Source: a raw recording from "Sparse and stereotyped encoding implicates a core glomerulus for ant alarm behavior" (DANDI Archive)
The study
The authors image odour-evoked calcium signals in the antennal lobe, the brain's first smell centre, of living clonal raider ants (Ooceraea biroi). They ask how alarm pheromones are represented across its glomeruli, and how alike this is between individuals.

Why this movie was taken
It is one of many recordings of alarm pheromones, general odorants or paraffin oil (negative control), and was not chosen for what it shows. A worker 91-98 days into adulthood (ObirOrco-QF2, 15xQUAS-GCaMP6s, ie1-DsRed) received 3% 6-methyl-5-hepten-2-one, an alarm pheromone, from 2.3 to 7.3 s. GCaMP6s in olfactory sensory neuron axons brightens as calcium rises. Right antennal lobe, two-photon; up is lateral, right is anterior, though the picture may be rotated or mirrored. Left: fluorescence, dim planes brightened. Right: rise over the first two volumes, black 0% or less to white +150%; falls are not shown. Forty volumes, about 1.2 s apart, 0-47.18 s; 0.385 µm per pixel. Each frame is a maximum projection of 8 of 33 planes (35-140 µm deep, 15 µm apart), so depths overlap and activity between planes can be missed. Sideways shifts were cancelled; depth drift and bleaching were not. Movement can cause speckle, patches or bright edges on the right.

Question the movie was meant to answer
Does calcium in the antennal lobe change around this odour pulse and, if so, where, when and for how long?

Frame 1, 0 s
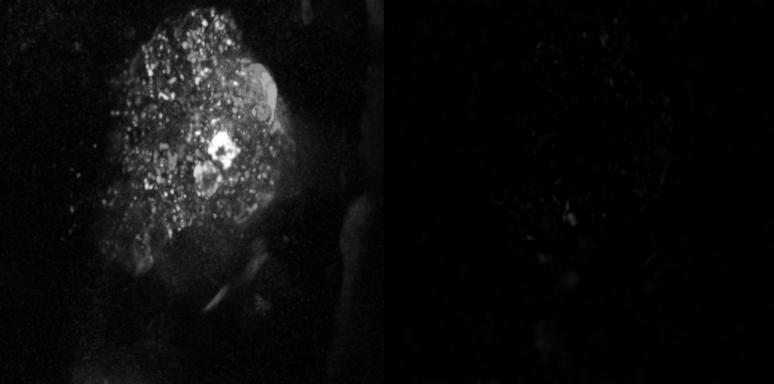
The antennal lobe is at rest here, with the odour still about two seconds away. Olfactory sensory neurons in the antenna send their axons into this lobe, where, as known from other insects, neurons sharing a receptor generally converge on one glomerulus and pass their signal to projection and local neurons. Clonal raider ants have about 500 glomeruli, far more than a fly. Airborne 6-methyl-5-hepten-2-one should open receptor–Orco channels on the antenna, and the resulting spikes should let calcium into the axon terminals, where GCaMP6s reports it. The experiment asks which glomeruli this alarm pheromone recruits: a few dedicated ones or many.

The lobe already shows uneven resting fluorescence: a very bright, lobed structure near its centre, a paler one beside it, a smooth rounded one at the anterior edge, and many small puncta. This probably reflects differences in indicator level, axon density and resting calcium, plus autofluorescence or labelled debris, so brightness alone does not mean activity. The change map is almost empty, with only a faint spot near the medial side of the lobe. Because this volume is part of its own baseline, that near-silence is partly built in, and the spot may be spontaneous fluctuation or slight movement.

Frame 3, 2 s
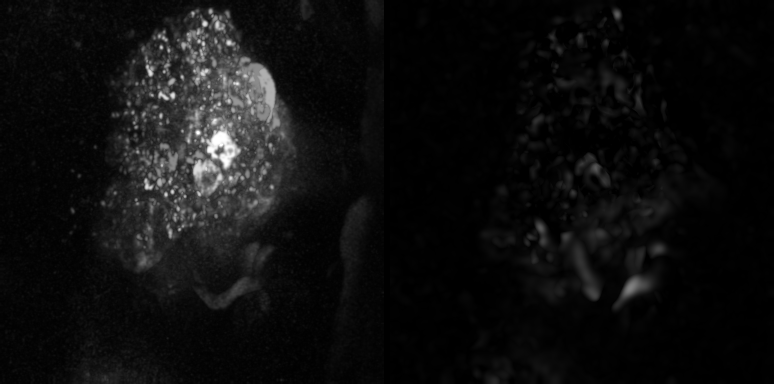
The brain has probably shifted in depth here, and no glomerulus has clearly responded yet. The valve opens at 2.3 s, so this volume covers roughly the first second of odour at most, and vapour must still reach the antenna, open receptors and drive enough calcium entry for slow GCaMP6s to brighten.

The best evidence for movement is the strand medial to the lobe: a straight oblique band at rest, it now appears as a continuous curve, as if another stretch of it had entered the imaged planes. I can't tell whether it is nerve, trachea or other tissue. In the change map, this strand gives the strongest signal, while the paler neighbour of the bright central structure gives a partial rim, the central structure itself stays dark and the lobe gives scattered flecks, rather than glomeruli filling in evenly.

The ant's muscles, gut or haemolymph pumping could push the brain this way. A startle to the air pulse is possible, but one shift cannot show that. A weak early calcium rise could be hidden beneath it.

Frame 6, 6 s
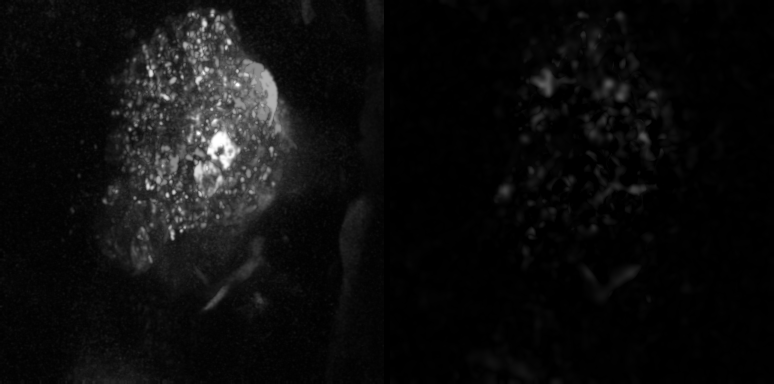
One small glomerulus at the posterolateral edge of the lobe has probably begun to respond to the alarm pheromone. It is absent from the change map at 4 s, appears within one volume by 5 s as a compact patch about 9 by 6 µm, and holds the same brightness at 6 s with the odour still on. This delay of about two and a half seconds after the valve opens fits odour delivery, calcium entry into sensory axon terminals and slow GCaMP6s. The same patch also brightens in the raw fluorescence, by roughly a quarter to a third.

A second, double-lobed patch lies anterior to it and is a weaker candidate. It is already faintly visible at 4 s, while the brain is displaced, and dims by about a third between 5 and 6 s. It could be another glomerulus, whose drop reflects receptor adaptation or local inhibition, or tissue shifted in depth.

Movement explains the posterolateral patch poorly: the medial strand is a straight band again, and its signal, the streaks near the medial border and the partial rim of the central structure's paler neighbour have faded by 6 s. The scattered flecks elsewhere remain ambiguous, and most of the lobe shows no clear rise, so recruitment looks sparse so far.

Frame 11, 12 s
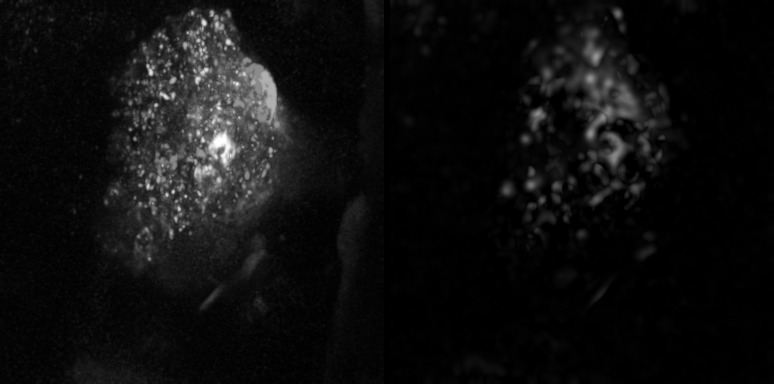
The posterolateral glomerulus probably stays active through the pheromone pulse and then lets its calcium fall. Its patch holds steady from 5 to 8 s, drops to about 70% of that level by 10 s, nearly three seconds after the valve closes, and to about half by 11 to 12 s. This smooth plateau and decay is what a sensory axon response should look like; lingering vapour, continued axon firing or slow calcium clearance and GCaMP6s decay could each explain the tail. At 10 s the medial strand is straight again after curving at 7 and 8 s, and the rest of the map is almost dark.

The anterior patch does not follow this course. It brightens at 8 s as more foci join it, dims at 10 s, then rises again at 11 and 12 s, up and down with the movement, so neighbouring glomeruli being recruited there is doubtful.

The broad rise at 11 to 12 s is probably not a second wave of recruitment. The bright central structure has changed outline and gained a crescent in the map, its paler neighbour has faded, and the punctum pattern has altered, as expected if the brain moved in depth. A real late response beneath this can't be excluded.

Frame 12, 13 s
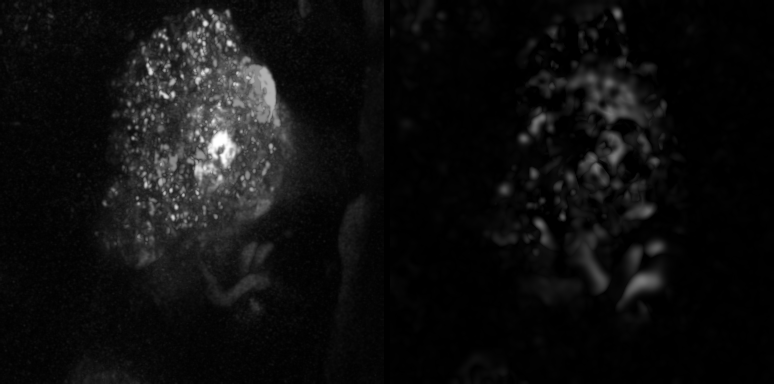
The brain has probably moved again, and further than before, so this volume says little about new odour-driven calcium. The tissue medial to the lobe changes most: the short straight strand of 12 s is now a bent, tube-like band with several stubby pieces beside it, and these give some of the strongest rises in the change map. Several separate structures outside the glomeruli appearing together within 1.2 s is better explained by new tissue entering the imaged planes than by sensory axons firing. The tube-like shapes would suit tracheae or nerve bundles, but I can't tell which.

Inside the lobe, the bright central structure has a fuller outline around a dark core, and its paler neighbour now shows rims in the map, again as expected from a depth shift. The diffuse rise has faded at the lateral tip but persists nearer the centre, which weakens the case for a late response without excluding one. The posterolateral glomerulus has fallen to roughly a third of its level during the odour, continuing its decay even as its surroundings brighten with movement. A few spots along the posterior edge stay put, and are probably displaced puncta, since the brightest of them rose with the shift at 12 s rather than with the odour.

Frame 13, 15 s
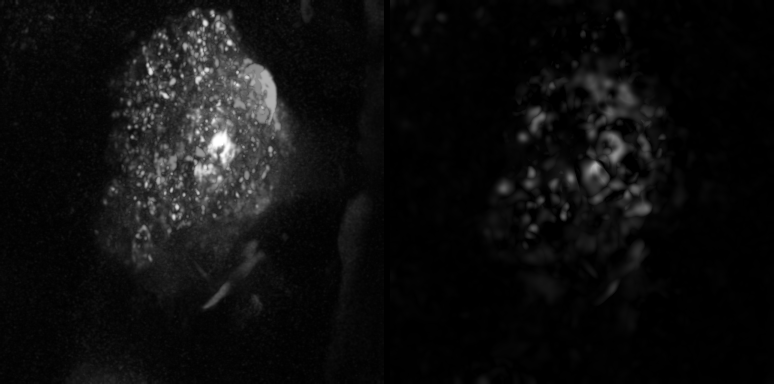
The brain has probably moved part of the way back toward its resting depth, about 7 seconds after the odour ended, and no new glomerular response stands out. The bent, tube-like band medial to the lobe has given way to a thin oblique strand, and the rises there have mostly faded. Such quick disappearance supports tissue passing through the imaged planes rather than sensory axons firing.

The lobe itself has not recovered: the central ring persists, and its paler neighbour now fills in where only its rims had risen at 13 s. An even fill is what calcium in a glomerulus could look like, but sharp dark edges around it and its change during movement make a depth shift likelier.

The posterolateral glomerulus keeps fading, to under a third of its level during the odour, while these other rises stay high, as slow clearance of axonal calcium would predict. The posterior-edge spots hold their places while the medial tissue rearranges, but the brightest of them rose with the movement at 12 s, so displaced puncta remain likelier than lingering calcium. The diffuse lateral rise is weaker and patchier, further weakening the case for a late wave of recruitment.

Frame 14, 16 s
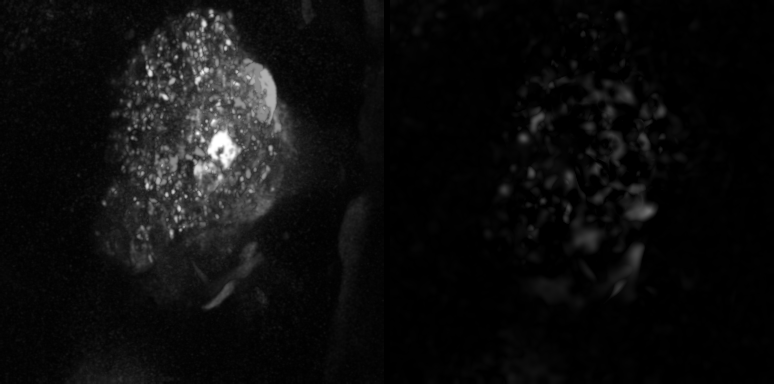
The posterolateral glomerulus has nearly finished its response, about 9 seconds after the odour ended: its patch is down to about a fifth of its level during the pulse, as expected when axonal calcium is pumped out and GCaMP6s relaxes. The brain is probably still shifting in depth meanwhile. The bright central structure's paler neighbour loses most of its filled-in rise within one volume. GCaMP6s can dim over about a second, but the bright structure beside it also rounds up again around a dark core, much as at 13 s, so a depth shift explains that loss better than ending axon activity.

The medial side behaves differently: a soft patch appears at the lobe's medial border, the one at its anteromedial edge broadens, and the strand beyond thickens. Because non-glomerular tissue changes alongside them, these patches are probably displaced tissue rather than newly recruited glomeruli.

The posterior-edge spots stay in place and dim slightly, which fits puncta returning toward their resting depth. The lateral rise weakens further, again giving no support for a late wave of recruitment.

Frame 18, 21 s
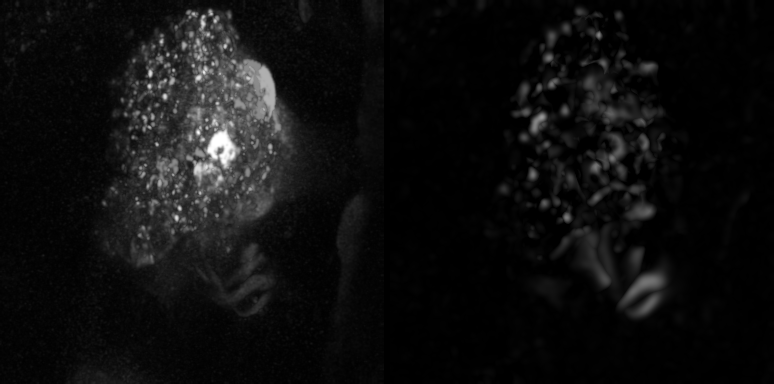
The brain is rocking in depth, and I see no convincing new odour response 10 to 14 seconds after the pulse ended. Bent, tube-like tissue medial to the lobe appears at 17 s, gives way to a thinner strand by 18 s, and returns more fully at 21 s. At 19 s the map is nearly dark medially, although the central ring persists, so the brain is probably only partly back at its resting depth.

Similar shifts near 2, 7–8 and 12–13 s suggest a recurring movement, perhaps from gut or haemolymph pumping, though sampling every 1.2 s could disguise a faster rhythm. The strand had already shifted slightly between 0 and 1 s, before the valve opened, which argues against a purely odour-driven cause.

The posterolateral glomerulus is near its resting level from 17 to 19 s. Its area brightens again at 21 s, but as scattered puncta rather than its own outline, just as the medial tissue bends, so this is probably movement. The posterior-edge spots weaken at 17–18 s, then strengthen by 21 s as the tissue shifts, which again favours displaced puncta. The faint lateral rise at 19 s could include residual axonal calcium, but it is too weak and patchy to count as a sustained response.

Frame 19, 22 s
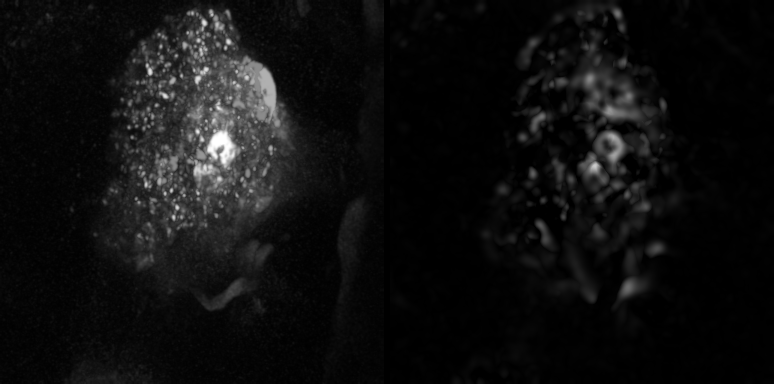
The brain is probably moving back from the displacement seen at 21 s, with no clear odour response some 15 seconds after the pulse ended. Medial to the lobe, the bent, tube-like pieces give way to one continuous curved strand, and their rises shrink within a single volume.

Inside the lobe, the bright central structure's partial ring closes around its dark core while its paler neighbour fills in, sharp-edged. This pairing also appeared at 15 s, after an earlier medial displacement. Its return without new odour suggests that it marks a depth the brain passes through, and strengthens the case against calcium in those structures, although spontaneous axon firing can't be excluded.

Several posterior-edge spots weaken as the medial tissue withdraws, again favouring displaced puncta. A diffuse rise strengthens lateral to the central structure. Renewed axonal calcium could look like this, but the broad rise at 11–12 s also came with movement, so I would not call it a late response.

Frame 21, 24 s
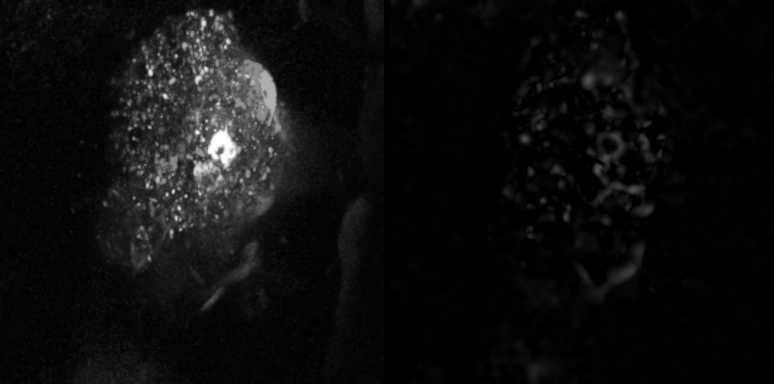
The brain is probably settling closer to its resting depth, and by 24 s, nearly 17 seconds after the pulse ended, most sensory axons show no clear calcium rise. The return happens in two steps. The tissue medial to the lobe straightens first, the curved strand becoming a thin oblique one by 23 s, while the central ring, its filled-in neighbour and the diffuse lateral rise persist. By 24 s these three dim together.

Decaying GCaMP6s could fade this fast, but a shared drop across such different structures, just after the strand moves, fits depth change better. It also further weakens the case for the lateral rise at 22 s as renewed axonal activity. A faint V-shaped rise medially and a broken ring show that the return is incomplete.

One soft lateral patch lingers weakly, between the two that rose during the odour. It was faint while the valve was open and has since risen and fallen with the central ring, so movement explains it better than residual calcium. Bleaching or depth change could also hide a small sustained response.

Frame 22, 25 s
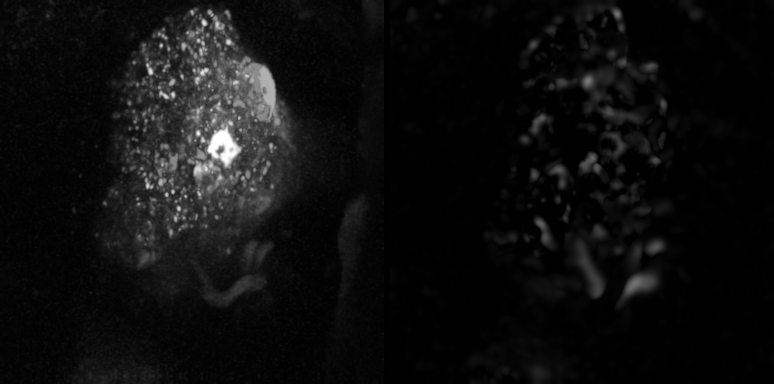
The brain has probably been displaced again, so at 24 s it was passing near its resting depth rather than settling there, as I suggested. Within one volume, the thin oblique strand medial to the lobe becomes a bent, tube-like band with stubby pieces beside it, much as at 13 and 21 s. These pieces and an elongated streak at the lobe's posteromedial edge give some of the strongest rises, while the puncta rearrange and the bright central structure fills out around its dark core.

Similar displacements near 2, 7–8, 12–13, 17 and 21 s make this look like a recurring movement every four to five seconds. It continues almost 18 seconds after the odour ended, which favours an internal pump such as gut or haemolymph over an odour-triggered startle, although slow sampling could distort the rhythm.

New curved patches inside the lobe arrive with this shift, so they are poor evidence for axonal calcium. The soft lateral patch persists, but it did not belong to the early odour-locked rise, so residual calcium there is unlikely.

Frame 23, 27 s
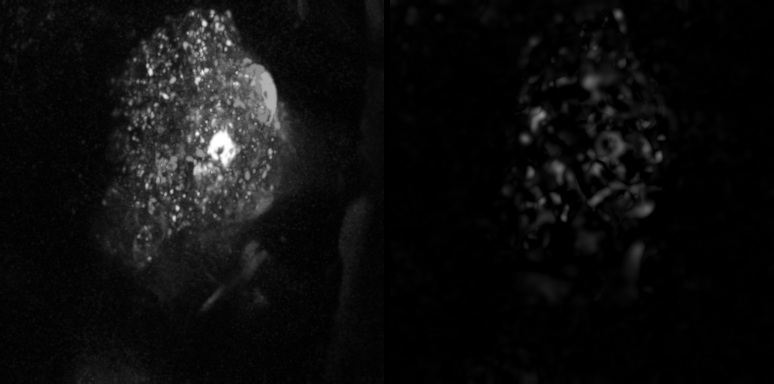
The brain is probably moving back from the displacement at 25 s, and nearly 20 seconds after the pulse ended I still see no convincing odour response. Medial to the lobe, the bent, tube-like band gives way to a straighter oblique strand, and the elongated rise at the posteromedial edge disappears within one volume.

Rises inside the lobe rearrange rather than simply fade. The ring around the bright central structure's dark core becomes more complete, short streaks appear medial to it, and a patch at the anteromedial edge strengthens, much as one broadened there at 16 s. Its return at a similar stage of the movement favours tissue brought into the imaged planes over renewed sensory axon firing.

The posterior-edge spots hold their places and brighten slightly as the medial tissue withdraws, the opposite of 22 s, so they do not track the displacement as simply as I suggested. Spontaneous activity there is possible. The soft lateral patch persists weakly, probably because the brain has not fully returned to its resting depth.

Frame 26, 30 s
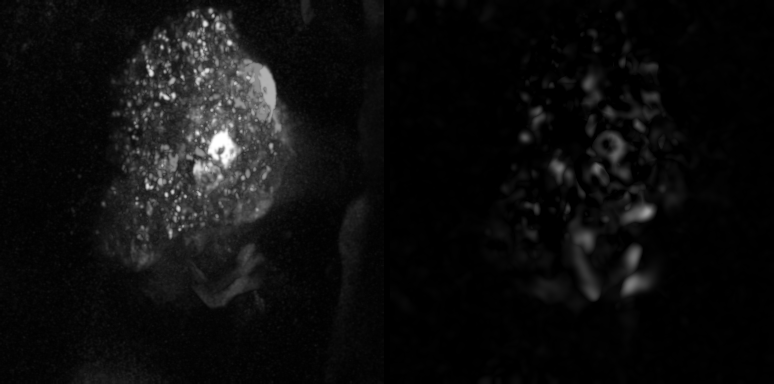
The brain is probably still rocking in depth, now with a slower drift beneath the rocking, and I see no convincing odour response nearly 23 seconds after the pulse ended. Medial to the lobe, the straight strand hooks into a curve at 28 s, largely straightens at 29 s and opens into a V-shaped band by 30 s. This return within about two volumes weakens my four-to-five-second rhythm, which may partly reflect slow sampling of a faster movement.

The anteromedial patch and a softer one at the medial border strengthen at 28 s and persist even as the strand straightens. Sustained axonal calcium could do this, but puncta at the posteromedial edge blur away by 30 s, so a lasting depth change is likelier.

The central ring barely changes. The posterior-edge spots dim overall, and the soft lateral patch brightens at 29 s then weakens, a flicker too brief to count as renewed sensory activity.

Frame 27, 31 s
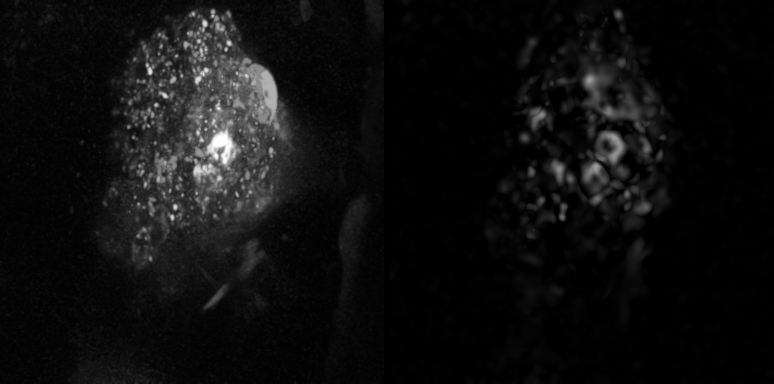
The brain has probably swung back from the displacement at 30 s, and nearly 24 seconds after the pulse ended no odour response stands out. Medial to the lobe, the V-shaped band collapses into a thin, straight strand and its strong rises almost vanish within one volume. The patch at the medial border disappears with them, the anteromedial one shrinks and dims, and puncta at the posteromedial edge sharpen again. This reversal weakens the slower drift I proposed at 30 s.

As the medial tissue withdraws, the central ring thickens, its neighbour fills in with sharp dark edges, and a diffuse rise spreads lateral to them. The same combination followed displacement at 22 s, so it probably marks a recurring depth rather than renewed sensory axon firing.

The soft lateral patch also brightens, but as part of this broader change. Spontaneous calcium there is possible, though its timing favours movement.

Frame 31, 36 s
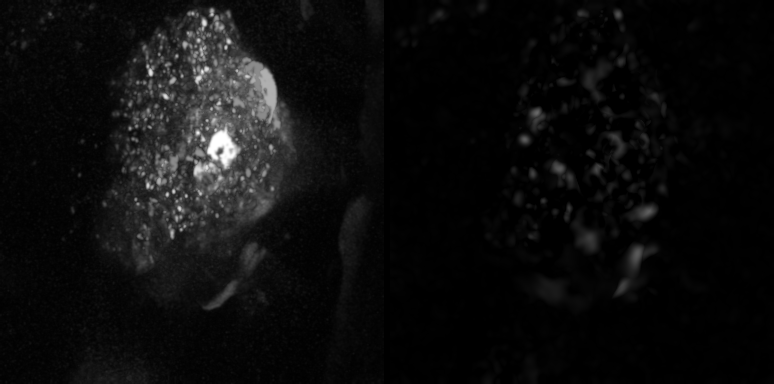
The brain is probably still shifting in depth, perhaps tilting or deforming, and nearly 29 seconds after the pulse ended I see no convincing odour response. The central ring and its filled-in neighbour persist through 35 s while the medial strand hooks, straightens and then thickens, so that pairing does not mark one depth of the whole brain, as I suggested at 31 s. Different regions may move unequally.

Between 35 and 36 s, the ring breaks up and its neighbour nearly goes dark, while the lateral rise, already weakening, becomes a faint patch. The patches at the medial border and anteromedial edge, which rose at 35 s alongside the strand, remain. Much the same happened at 16 s, which favours recurring displacement over axonal calcium decay. Faint puncta appearing outside the posterolateral lobe from 34 s also suggest new tissue in the imaged planes.

The posterior-edge spots dim at 34 s, recover and outlast the ring. Spontaneous activity is possible, but a lasting offset from the resting depth could also hold them there.

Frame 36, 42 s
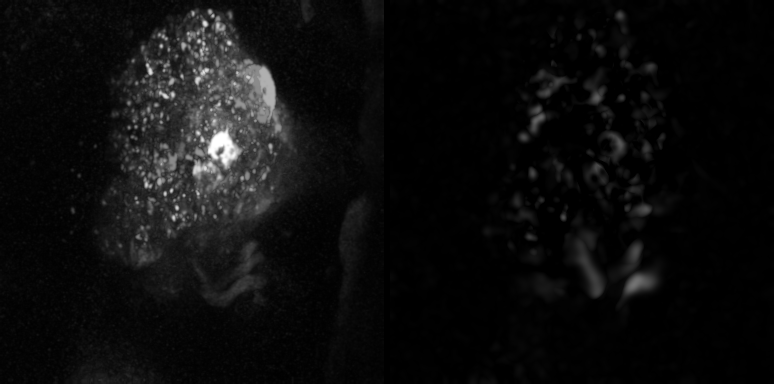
The brain is probably staying displaced for longer now, and nearly 35 seconds after the pulse ended I still see no convincing odour response. Medial to the lobe, the strand opens into a V-shaped band at 38 s, retreats to two thin arms at 39 s, then returns by 40 s and holds through 42 s. The two-armed form at 39 s is not new: it resembles the strand at 23 and 24 s, so it marks an ordinary withdrawal. The three displaced volumes in a row suggest a longer push, though slow sampling could also mimic a sustained shift.

The anteromedial patch brightens with the V at 38 s but is faint at 40 s, when the V is again strong, which supports uneven movement or deformation of the tissue. One posterior-edge spot flares at 39 s, as the medial tissue withdraws, then dims. Spontaneous axon firing could do this, but a single volume can't separate it from movement.

Small lateral foci strengthen at 41 to 42 s alongside the central ring. One lies where the posterolateral glomerulus responded, but as a broken rim around a dark middle rather than a filled patch, so displaced tissue is likelier than renewed calcium.

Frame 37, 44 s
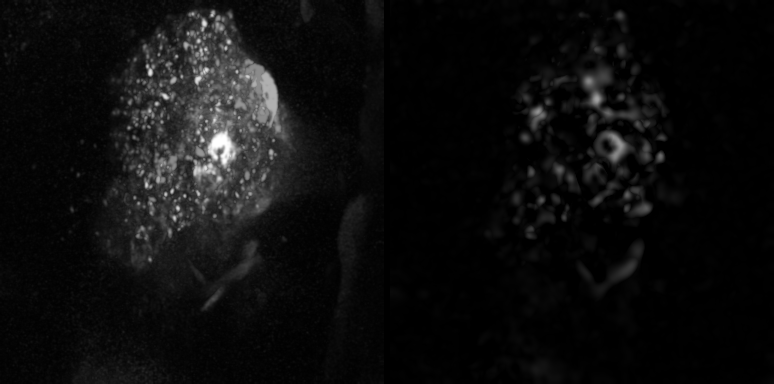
The brain has probably swung back from its longer displacement, and nearly 37 seconds after the pulse ended I see no convincing odour response. Medial to the lobe, the thick V-shaped band thins to two arms and its strong rises mostly fade within one volume. The arms look much as they did at 24 s, so this is a familiar stage of the rocking rather than evidence of a slow drift.

As the medial tissue withdraws, the bright central structure's partial ring closes and strengthens, and a soft lateral patch brightens with a compact spot beside it. Sensory axons firing spontaneously could light that patch, but lateral rises also accompanied withdrawal at 22 and 31 s, so movement is likelier. The posterolateral site of the early response does not gain with them, and its broken rim has gone.

The anteromedial patch hardly changes, while a posterior-edge spot brightens by about half. That the anteromedial patch stays steady while the strand shifts fits uneven deformation, although slowly changing axonal calcium can't be excluded.

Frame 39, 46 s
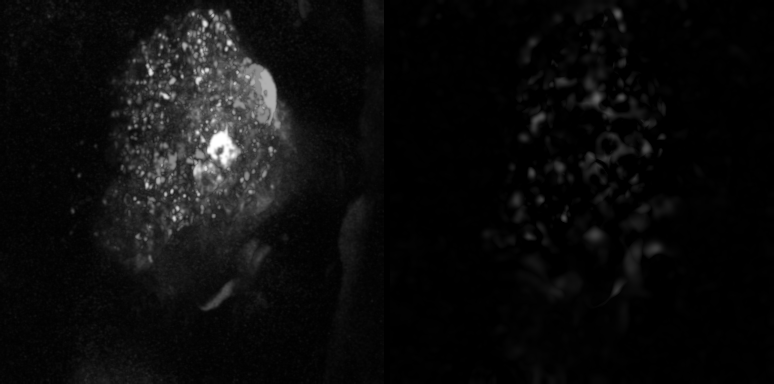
The brain is probably still rocking through its resting depth, with no convincing odour response nearly 39 seconds after the pulse ended. At 45 s the medial tissue is fully withdrawn, a thin oblique strand with a slender side arm, and its rises fade while the central ring, the soft lateral patch and the anteromedial patch all dim sharply. One volume later the side arm has gone and the strand has thickened into a slightly hooked band much like those at 28 and 36 s, so the next displacement is probably beginning. A blurred patch appears along the medial border, yet the ring stays weak, again pointing to uneven tissue movement.

The anteromedial patch's sudden loss weakens the slow calcium change I left open at 44 s. The posterior-edge spots fade more gradually, so weak spontaneous axon activity remains possible there.

Across the recording, the posterolateral glomerulus remains the best candidate for a pheromone response: it switched on by 5 s, held through the pulse and faded by about 16 s without following the movement. The anterior patch is weaker evidence, because it has brightened again with later shifts. Movement could have hidden weaker responses elsewhere.

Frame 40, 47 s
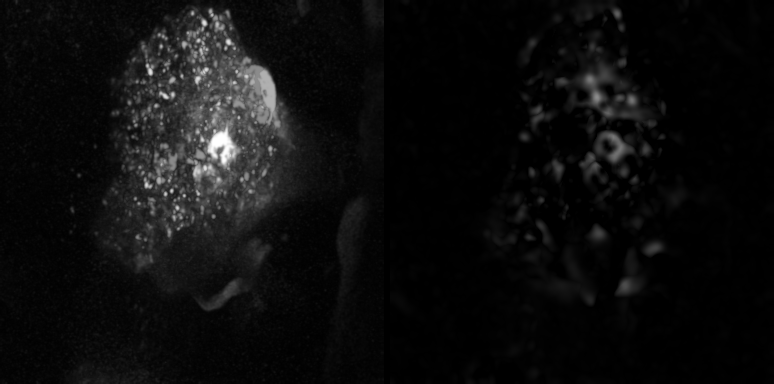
The brain has probably been displaced further since 46 s, and nearly 40 seconds after the pulse ended the recording closes with no convincing late odour response. Medial to the lobe, the slightly hooked band bends into a fuller curve and its V-shaped rise strengthens, while the bright central structure's ring closes and strengthens around its dark core. Several foci and a diffuse rise brighten lateral to it within the same volume.

Sensory axons firing spontaneously could light those lateral foci, but the same combination of curved strand, stronger ring and lateral rise appeared at 22 s, so recurring movement is likelier. The patch at the medial border persists and the posterior-edge spots barely change, again suggesting uneven deformation.

This late rise also helps to sort the early candidates. It covers the area of the anterior patch, so movement alone can brighten that part of the lobe and may explain part of what rose there during the odour. The site of the posterolateral glomerulus stays near its resting level. That strengthens the case that its rise at 5 s, its plateau and its smooth fall reported calcium in sensory axons.

